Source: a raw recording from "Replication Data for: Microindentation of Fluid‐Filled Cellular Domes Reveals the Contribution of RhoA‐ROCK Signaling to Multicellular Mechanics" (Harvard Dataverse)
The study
The authors use a micro-tensiometer to indent fluid-filled domes, places where a cultured cell monolayer lifts off the dish, to examine RhoA-ROCK signalling in multicellular mechanics. Cell type and species are not stated; a lab sheet suggests iPSC-derived choroid-plexus-like epithelium (inferred).

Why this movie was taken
It is one of a collection from a permeability assay with 4 kDa dextran, in which nine fields were each recorded twice at '0hr' and twice at '2hr' of Rho activation, with no untreated time-matched control. This is field 3, first of its four recordings, labelled as baseline before Rho activation. Live monolayer, top view, one panel. Grey is 488 nm-excited fluorescence, inferred to be the dextran; darker areas then have less dye in the optical section. There is no cell label, domes are not annotated, and the bright specks are unidentified. Single confocal plane, 4x/0.2 NA, 3.04 µm/pixel, field 3.1 mm wide; 8 frames, 78 s apart, 0 to 547 s. Times of dextran and drug addition are not recorded; no stimulus is recorded during the movie. Contrast is fixed and linear, set for this movie, with the brightest specks clipped, so brightness cannot be compared between movies. A very weak 561 nm channel is omitted.

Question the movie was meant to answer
Before Rho activation, how is the dextran signal distributed across this field, and does it change over about 9 min?

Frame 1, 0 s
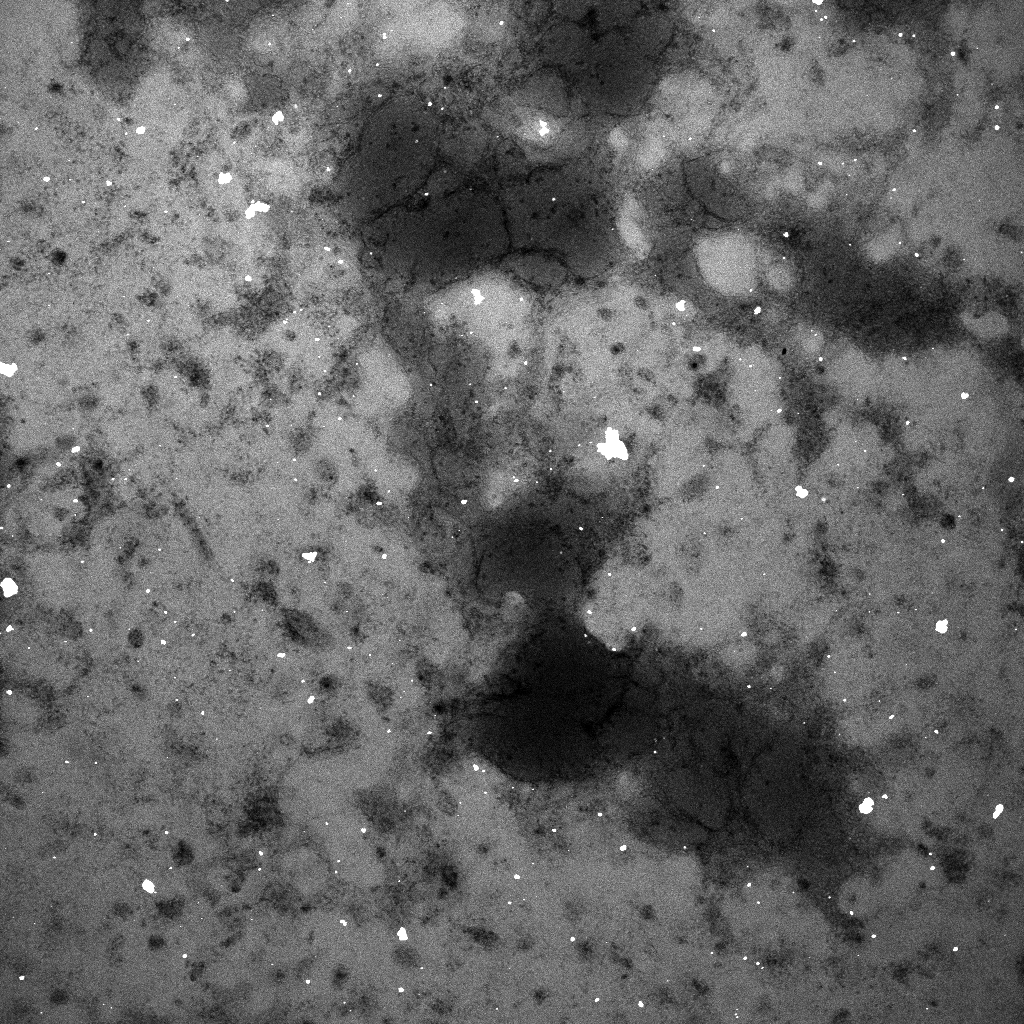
The system is a living epithelial monolayer that seals one fluid compartment from another. In epithelia generally, tight junctions restrict passage between cells, while ion transport draws water across the sheet; where fluid collects underneath, the sheet lifts into a dome. RhoA-ROCK signalling drives actomyosin contraction, which can tension the sheet and strain or remodel its junctions. The 4 kDa dextran is small enough to test the paracellular route, so its distribution reports where the barrier excludes or admits solute. This recording is the baseline before Rho is activated.

The dextran is already unevenly distributed. It fills most of the field, but several smooth-edged, lobed territories, some about half a millimetre across, hold much less of it. These are probably domes whose dye-poor fluid is kept apart by an intact epithelium, although thick tissue or cells displacing the dye would look similar. Thin dark lines crossing them may be folds or seams between adjoining lobes. Rounded dextran-rich pockets, one about 200 µm wide, sit beside the dark territories and could be dye-filled hollows or domes that have admitted tracer. Small dark spots elsewhere may be cell clusters or debris. One frame cannot separate steady exclusion from slow filling; the following minutes will test that.

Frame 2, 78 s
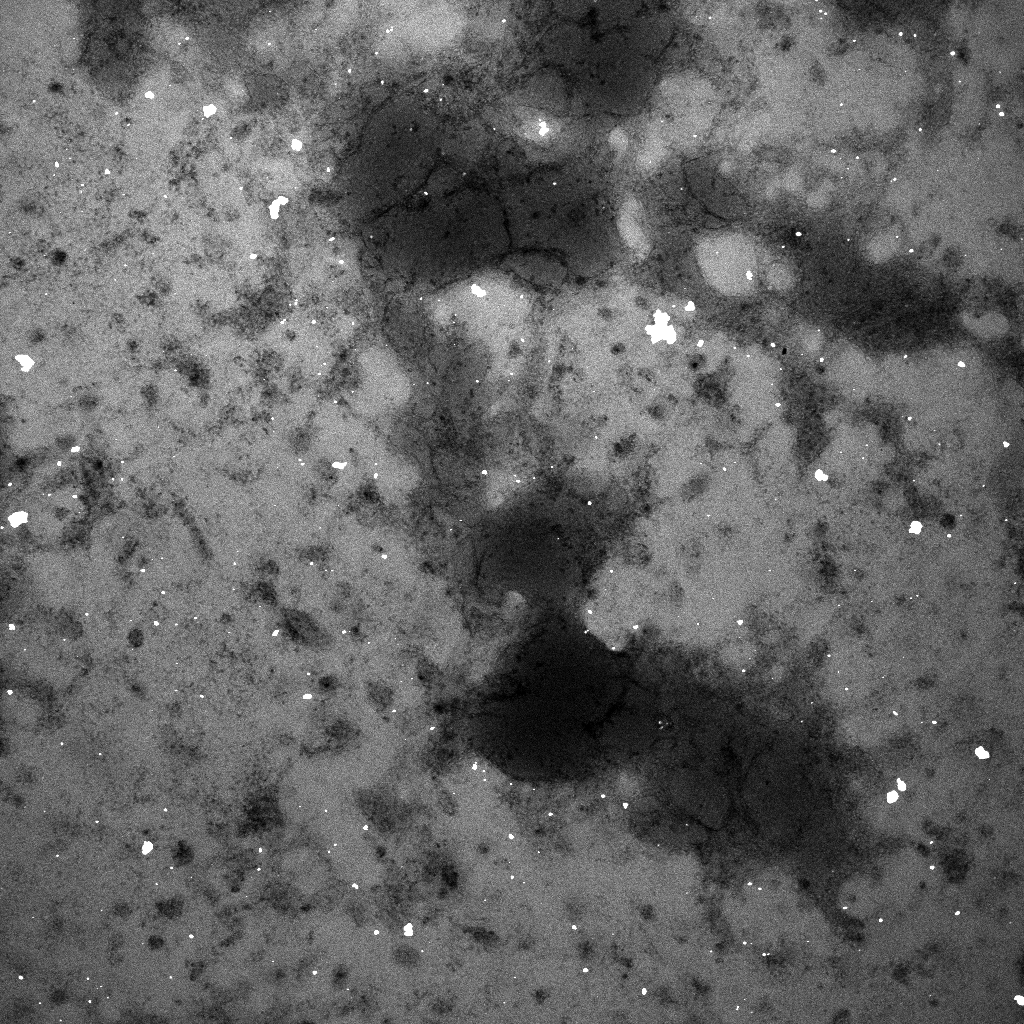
The epithelium keeps its dextran-poor and dextran-rich compartments separate over this interval: the dark lobes, the lines crossing them and the rounded bright pockets hold their outlines, with no clear filling or emptying. That persistence is informative. In free water, 4 kDa dextran would be expected to diffuse on the order of 100 µm in 78 s, so an open connection should have visibly softened these borders. Either an intact cell layer is restricting the tracer, or cells and tissue occupy the dark volumes; slow leakage remains possible.

The fluid, by contrast, is moving. The largest bright aggregate appears to have travelled nearly 400 µm, about 5 µm/s, while the tissue pattern beneath stayed in place, and many other specks also changed position. These are probably loose dye clumps or debris carried by convection in the medium, not cells migrating. A few specks stayed put, such as one beside the upper dark lobes, and are probably stuck to the epithelium.

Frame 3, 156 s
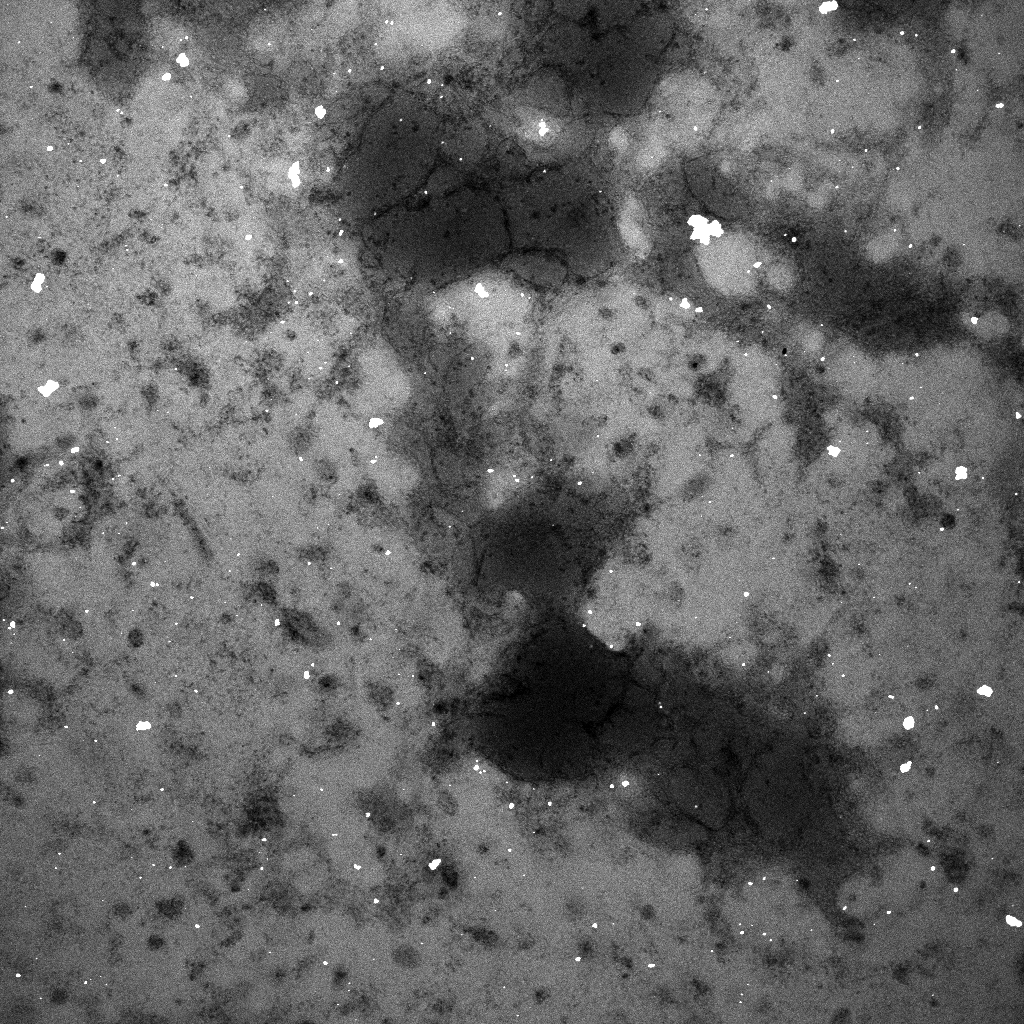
The monolayer still keeps its dye-poor and dye-rich compartments apart, and no dome visibly fills, collapses or spreads. The dark lobes, their seams and the rounded bright pockets keep their outlines while fluid outside them keeps moving, and such stirring should quickly blur any border that was only a gradient in open medium. The borders are therefore probably physical, made by epithelium, though this cannot show whether the dark volumes hold dye-poor fluid or solid tissue.

The drift supports convection: the largest aggregate moved about 330 µm (roughly 4 µm/s), crossing a dye-poor band to the edge of a bright pocket without disturbing either. Many other large specks moved broadly the same way at different speeds, perhaps at different heights, rather than streaming out of a dome as a leak might make them do. The small dark spots stayed fixed throughout, so they are probably cells or material attached to the sheet, not floating debris.

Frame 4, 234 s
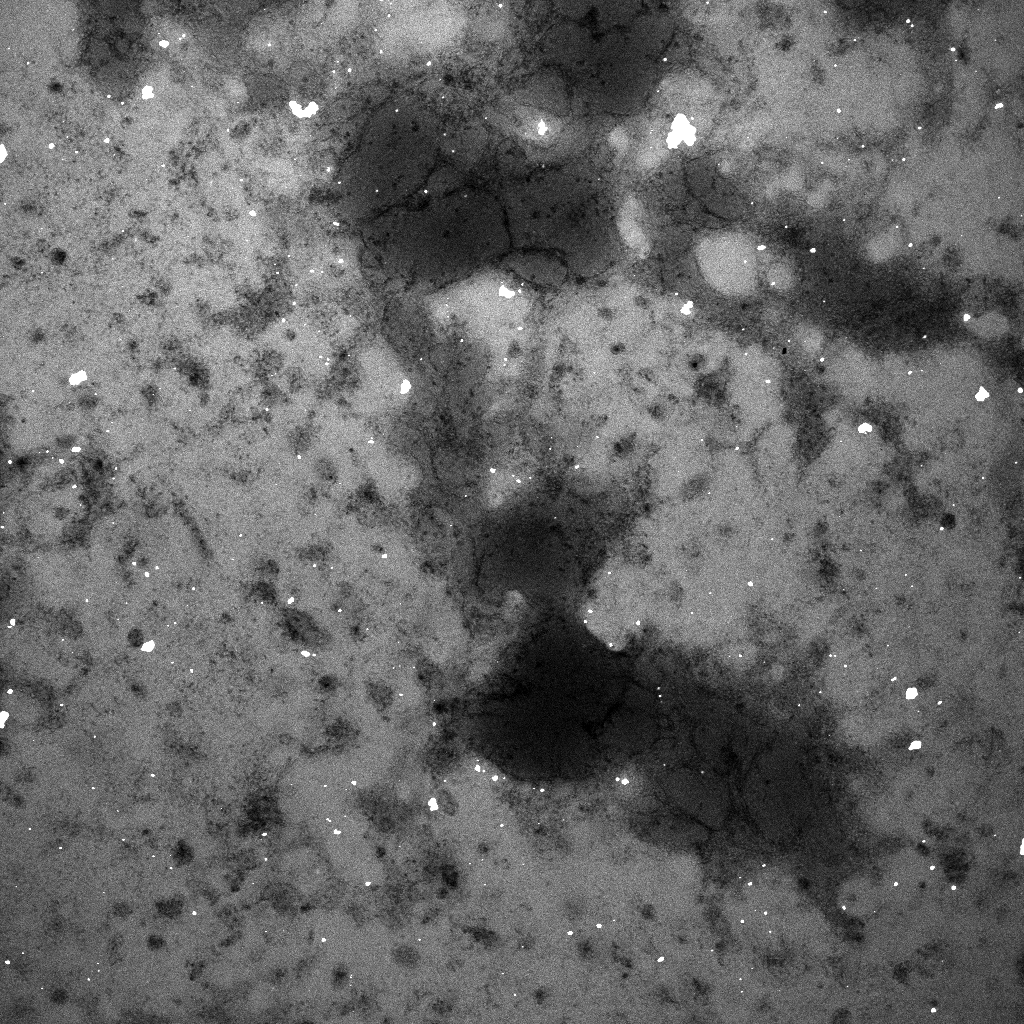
The epithelium is still holding its compartments in place nearly four minutes in. The dark lobes keep their area, the seams between them keep their branching, and the bright pockets stay sharp-edged. An unobstructed 4 kDa dextran gradient would probably have blurred over 200-300 µm by now, as wide as the larger pockets. The stability excludes a wide opening, but not a modestly leaky barrier: if the domes are about 100 µm tall (a guess), ordinary paracellular leakage would take hours to fill them. Steady seams also give no sign of the sheet contracting or relaxing, as expected for a baseline.

The fluid outside keeps drifting. The largest aggregate left the bright pocket's edge and moved about 300 µm, again near 4 µm/s, and the pocket's outline did not change. Most other large clumps went the same general way but more slowly, while one beside the upper dark lobes moved about 80 µm sideways, so the flow is uneven, perhaps varying with height or steered by tissue relief.

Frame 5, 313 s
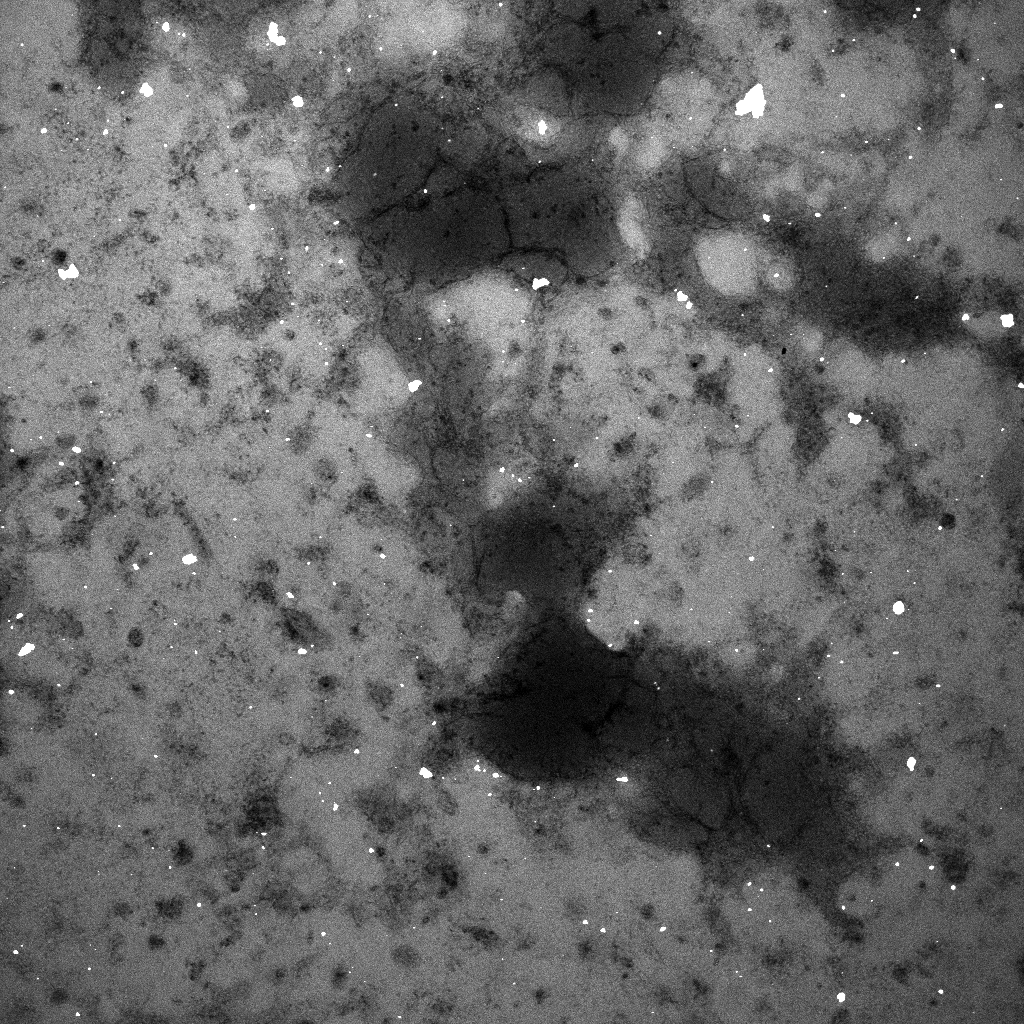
The epithelium still shows no measurable exchange of dextran across its borders after five minutes. The dark lobes, their seams and the bright pockets match the previous frame. Because the fluid outside keeps moving, it should keep resupplying dextran to these borders, so a shortage of tracer outside is unlikely to explain why the dark lobes stay poor in dye. That fits a tight barrier or solid tissue, and a slow leak is still possible.

The largest aggregate moved about 235 µm, or 3 µm/s, slower than before. The medium as a whole shows no sign of settling, since several other clumps in widely separated places moved 240-320 µm, so this aggregate probably entered slower fluid. By contrast, several specks along the lower rim of the large central dark lobe, and at the edge of the bright pocket above it, barely moved. They are probably stuck to the cells or caught where the sheet's height changes, which would suit a raised dome margin without proving one.

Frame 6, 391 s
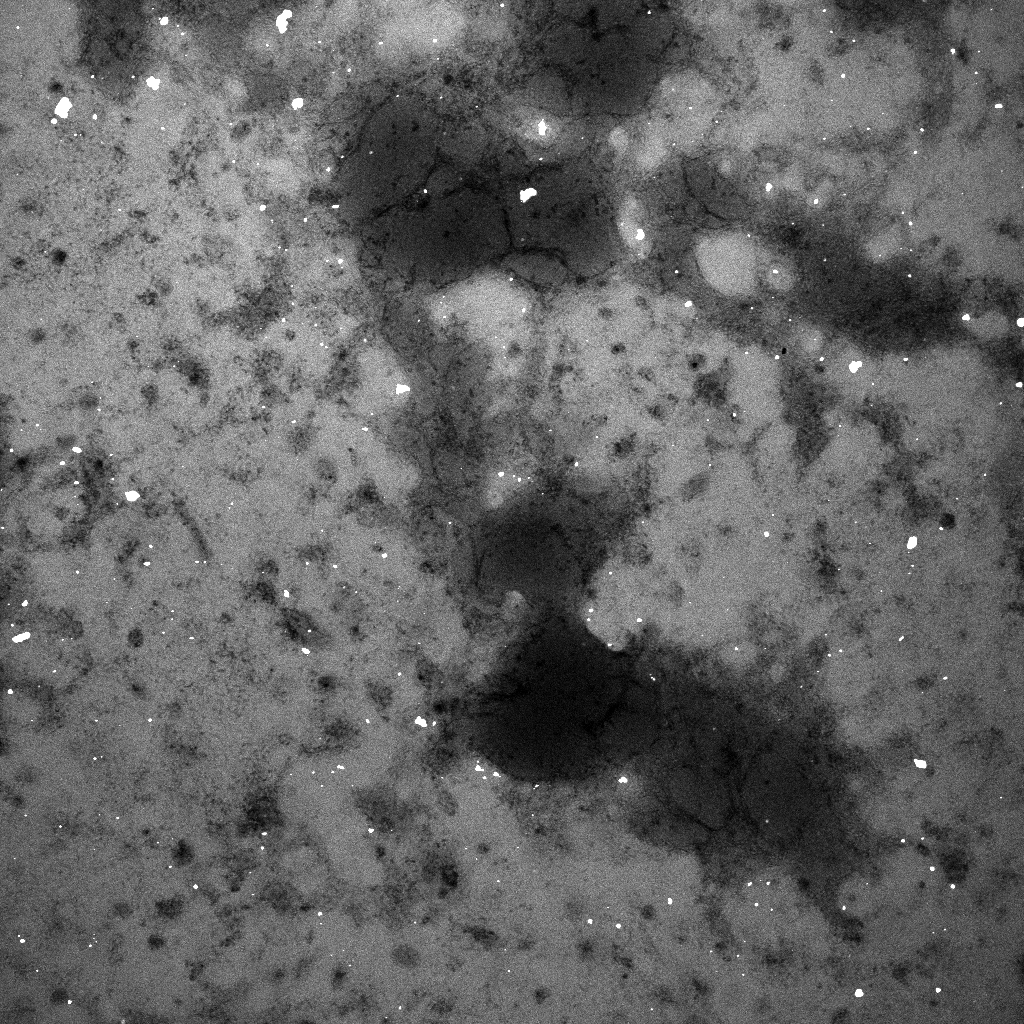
The epithelium keeps its dye-poor and dye-rich compartments separate through six and a half minutes, with no lobe or bright pocket visibly filling, draining or changing outline. Particles now show what lies over them. A clump that had sat at the rim of the upper dark territory appears to have travelled about 270 µm (3.5 µm/s), past its curved seam and onto the lobe, and a group of tiny specks has crept roughly 200 µm over the paler lower lobe since 0 s. The moving medium therefore probably extends above these territories, which fits low domes or tissue mounds covered by fluid. A dark lobe can then persist directly beneath dextran-bearing medium only if cells block its entry or fill the space.

A clump has also appeared inside the narrow bright pocket beside the upper lobes. It probably came from the tissue edge about 230 µm away, where a similar one has gone, so this pocket may be open to the medium above, although the clump could be resting on a roof.

The largest aggregate is gone. Its last speed and heading would have left it in view, so it sped up and turned, left the optical section or broke apart. Other clumps shifted anywhere from almost nothing to about 260 µm, typically less than before. Two specks on the central lobe's lower rim stayed put, still consistent with attachment to the sheet.

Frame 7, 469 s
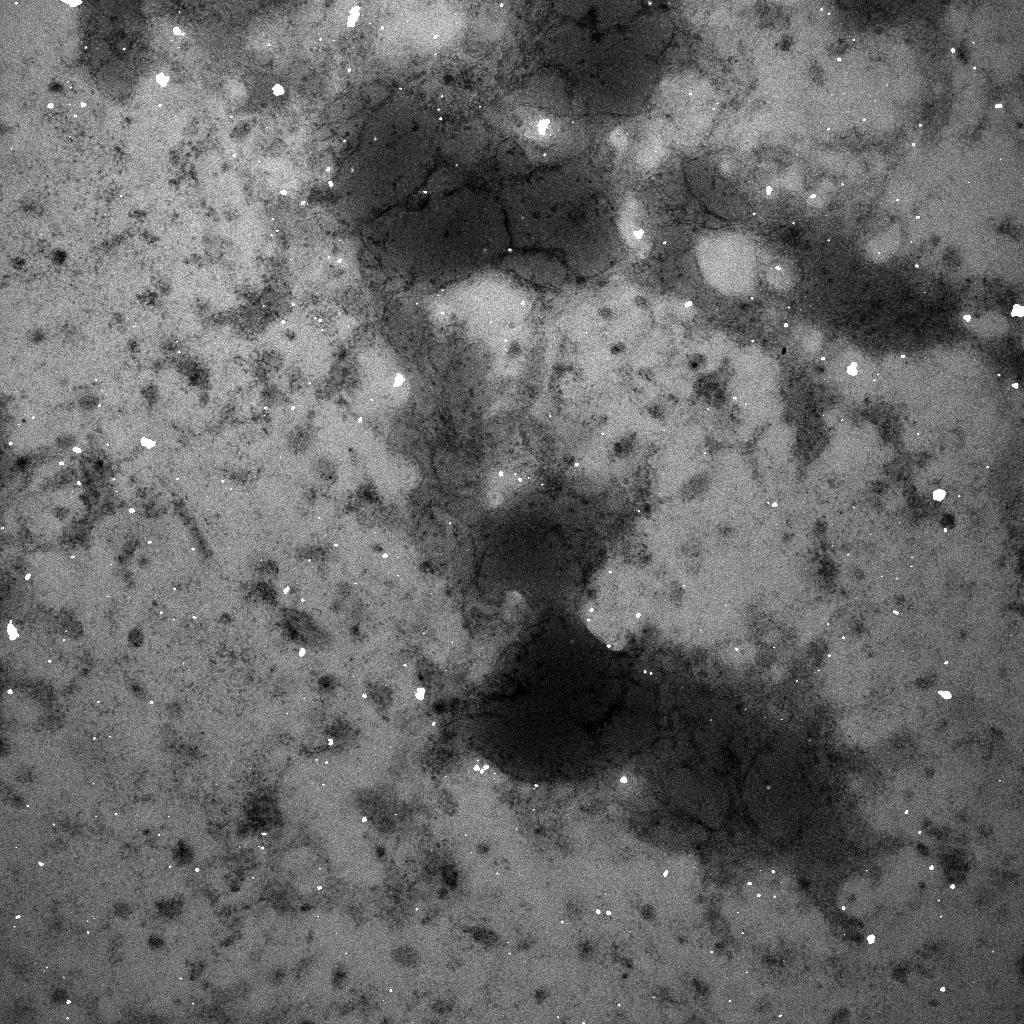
The epithelium still holds its dye-poor and dye-rich territories apart at nearly eight minutes: the lobes, their seams and the bright pockets show no clear change in outline or contrast. Whatever maintains these borders, intact cell layers or solid tissue, is stable on this timescale before Rho activation.

The bright pockets now offer a small clue. The clump that had newly reached the narrow pocket beside the upper lobes has stayed where it stopped, and one in the small pocket next to the large round one barely moved, while four large clumps in widely separated, mostly open regions moved about 165-225 µm in broadly the same direction (2-3 µm/s). The pockets are therefore perhaps sheltered hollows open to the medium, where debris settles, though clumps stuck to a dome's roof would also stay still.

The clump over the upper lobe has left it and probably joined the stationary one in the neighbouring bright patch, about 210 µm further along the drift, because that clump now has an added lobe. Its crossing of the dark territory without stopping fits medium flowing over the top.

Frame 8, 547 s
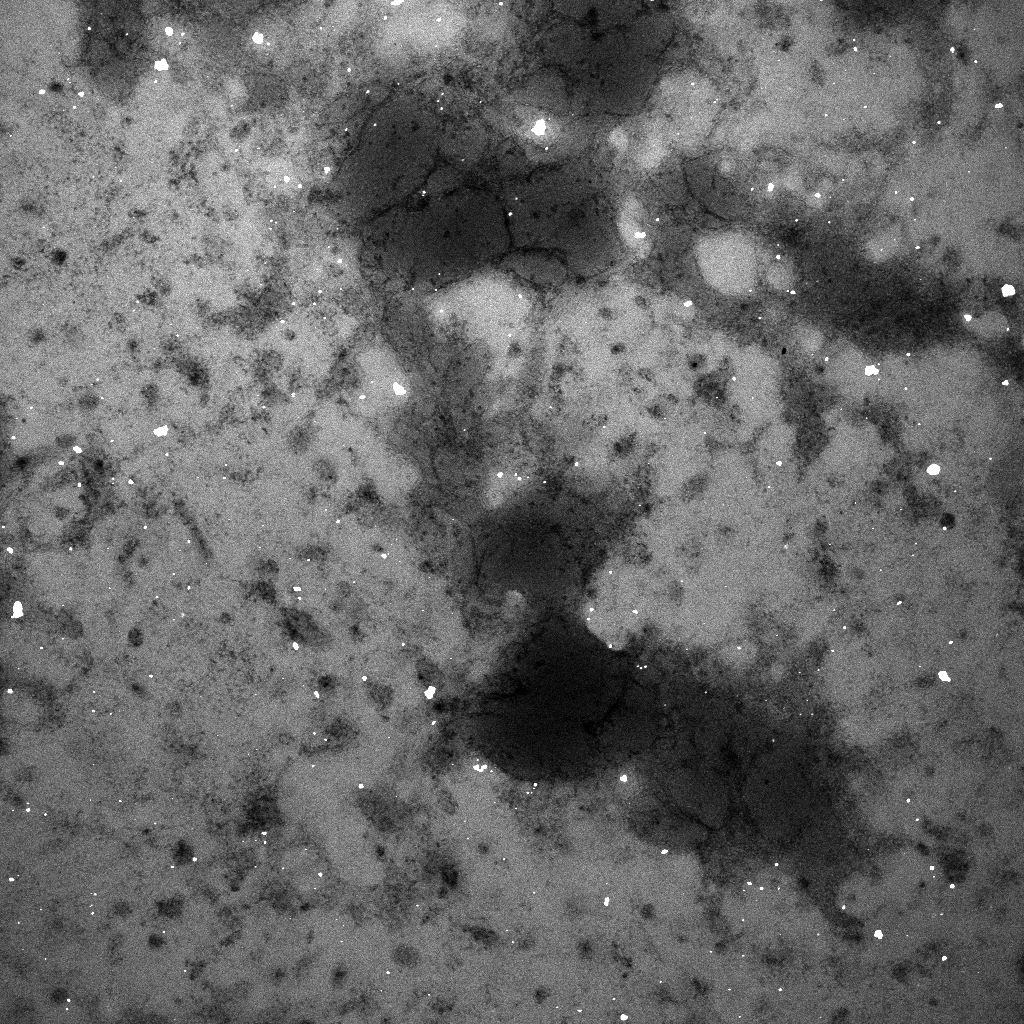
The epithelium ends this baseline recording as it began, with dye-poor lobes, branching seams and dextran-rich pockets showing no clear change in outline. The medium has quietened: most large clumps in open regions moved only about 25-80 µm (0.3-1 µm/s), more than half of them still roughly with the earlier drift, although one near the top may have gone about 170 µm. The borders look the same in slow and faster flow, so stirring is unlikely to shape them; tight cell layers or solid tissue remain the better explanations.

The clump in the narrow pocket stayed still again, but the speck in the small pocket beside the large round one appears to have shifted about 35 µm, as far as some clumps outside, so shelter inside the pockets is not established.

Before Rho activation, then, dextran is strongly uneven but stable for nine minutes: the sampled lobes, pockets and open areas each changed by less than about 3% of the field's median signal, and the borders measured stayed within about 3 µm. Slow leakage over hours remains untested, so filling seen at 2 h could reflect ordinary permeability as well as Rho, without a time-matched control.

